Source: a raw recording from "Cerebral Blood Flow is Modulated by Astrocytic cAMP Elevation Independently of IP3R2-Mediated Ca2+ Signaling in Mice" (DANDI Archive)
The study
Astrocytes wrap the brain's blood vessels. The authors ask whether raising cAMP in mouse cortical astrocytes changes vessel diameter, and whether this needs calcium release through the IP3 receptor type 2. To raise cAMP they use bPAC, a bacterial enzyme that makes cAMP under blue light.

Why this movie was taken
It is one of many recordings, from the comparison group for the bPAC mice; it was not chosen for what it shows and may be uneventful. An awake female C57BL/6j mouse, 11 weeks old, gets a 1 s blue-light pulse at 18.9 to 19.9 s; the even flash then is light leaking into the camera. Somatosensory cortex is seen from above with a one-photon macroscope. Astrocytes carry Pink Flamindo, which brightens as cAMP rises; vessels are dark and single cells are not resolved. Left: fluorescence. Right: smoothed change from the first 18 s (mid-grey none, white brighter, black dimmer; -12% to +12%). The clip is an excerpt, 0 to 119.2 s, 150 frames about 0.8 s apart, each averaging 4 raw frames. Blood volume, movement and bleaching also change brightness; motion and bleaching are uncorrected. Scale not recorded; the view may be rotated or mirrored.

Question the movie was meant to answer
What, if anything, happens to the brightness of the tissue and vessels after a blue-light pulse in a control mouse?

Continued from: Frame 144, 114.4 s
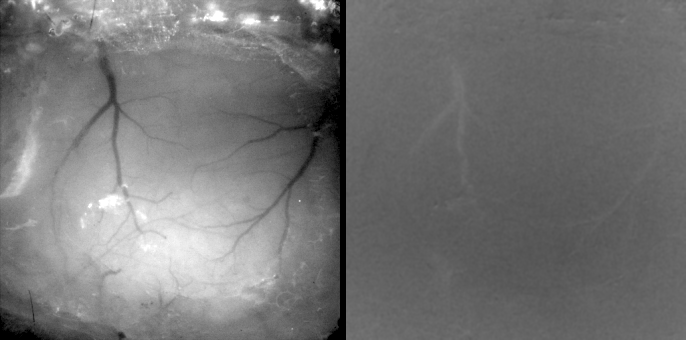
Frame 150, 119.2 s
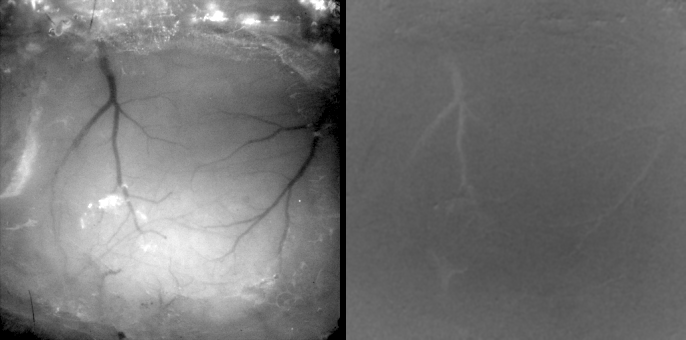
The cortex ends the recording with its surface vessels still fluctuating. The first tree stays brighter than the tissue until 116.8 s, then fades, most completely in its upper trunk, by 118.4 s as the tissue dims to nearly four percent below baseline. It brightens again within one frame at 119.2 s, along with the second tree's main vessel and the short vessel beyond the first tree's tip, while the tissue recovers slightly. A brief filling followed by mild emptying, driven by arousal or pressure, would fit; the vessels hold their position, so movement is a small contributor at most.

One caution applies to these late emptyings: the vessels stand out from dimmed tissue but are themselves about two percent below their own baseline, so slower bleaching of their weaker signal could explain part of the contrast, though not its rapid changes.

A hundred seconds after the light, this control cortex shows no sustained astrocyte cAMP rise and no lasting dilation. Only the brief flash is clearly tied to the pulse; resting vascular swings and probably slow bleaching explain the rest. One trial cannot exclude a small response hidden within them.

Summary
Astrocytes wrap the cortex's vessels, and mural cells set vessel tone. Pink Flamindo reports astrocyte cAMP as a pooled glow that blood absorbs, so brightness mixes cAMP with blood volume. Before the pulse, this cortex already fluctuated: vessels and tissue darkened together at 8.8 and 12.8 s, probably filling with blood, and brightened at 17.6 s, probably emptying. The pulse at 18.9 to 19.9 s gave an almost instant flash; its tail was left at 20.0 s and gone by 20.8 s. Small emptyings resumed within 3 s, and tissue swung with them, back to baseline at 27.2 s. Larger emptyings followed near 38.4, 48.0, 62.4 and 84.8 s. In three of them (38.4, 62.4 and 84.8 s) the first tree's upper trunk also narrowed by about 8 to 12%. Tissue returned to baseline at 61.6 and 84.8 s but was three to four percent dim at the end, most in the brightest region, which suggests slow bleaching beneath the blood changes. Arousal, movement or pressure probably drove the swings, though none was measured; the brain shifted slightly at 39 and 84.8 s.

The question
After the blue pulse, this control cortex shows no sustained tissue brightening, local astrocyte hotspot or lasting vessel darkening. The movie answers partly. The flash is mainly leaked light, and its loss by 20.8 s argues against a cAMP rise; in one bPAC mouse of the same dataset, tissue stayed nearly 12% brighter for over 20 s. The faint vessel darkening at 20.8 s is no larger than before the pulse. The emptyings at 38.4 and 84.8 s are two to three times larger than any in the short pre-pulse period, but they come about 19 and 65 s after the light, and another awake trial from the same mouse shows similarly irregular emptyings at other times. The late dimming is more likely bleaching plus blood volume. However, the flash hides any response during the light, and one trial on a moving baseline cannot exclude a small effect.

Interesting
1. The first tree's upper trunk narrows during the largest emptyings, by about 8% at 38.4 s, 10% at 63.2 s and 12% at 84.8 s, while lost focus would widen it. At 39 and 84.8 s the brain also shifts slightly, so the mouse may have moved. In other awake mice, running lowers blood content in large draining veins [PMC11931294]. Moderate confidence in narrowing, low in the cause, because vessel type and behaviour are unknown. Artery and vein labelling with locomotion and pupil tracking would test it.

2. The two trees swing together, with no consistent leader, and surface vessels change slightly ahead of tissue on average, by less than a frame. Yet after 84.8 s tissue refills while the trunk is still narrow, and far branches darken at 63.2 and 86.4 s while the trunk stays bright. A shared drive acting on segments of different tone would fit. Moderate confidence in the timing, low in the cause. Faster imaging with capillary measurements would help.

3. The swings may depend on the waking state: in an anaesthetised recording of the same mouse, vessel contrast barely fluctuated outside a 3 s pulse. Low to moderate confidence, from one recording with a different pulse. Repeated awake and anaesthetised trials without light, with a cAMP-insensitive sensor, would separate state, light and bleaching.

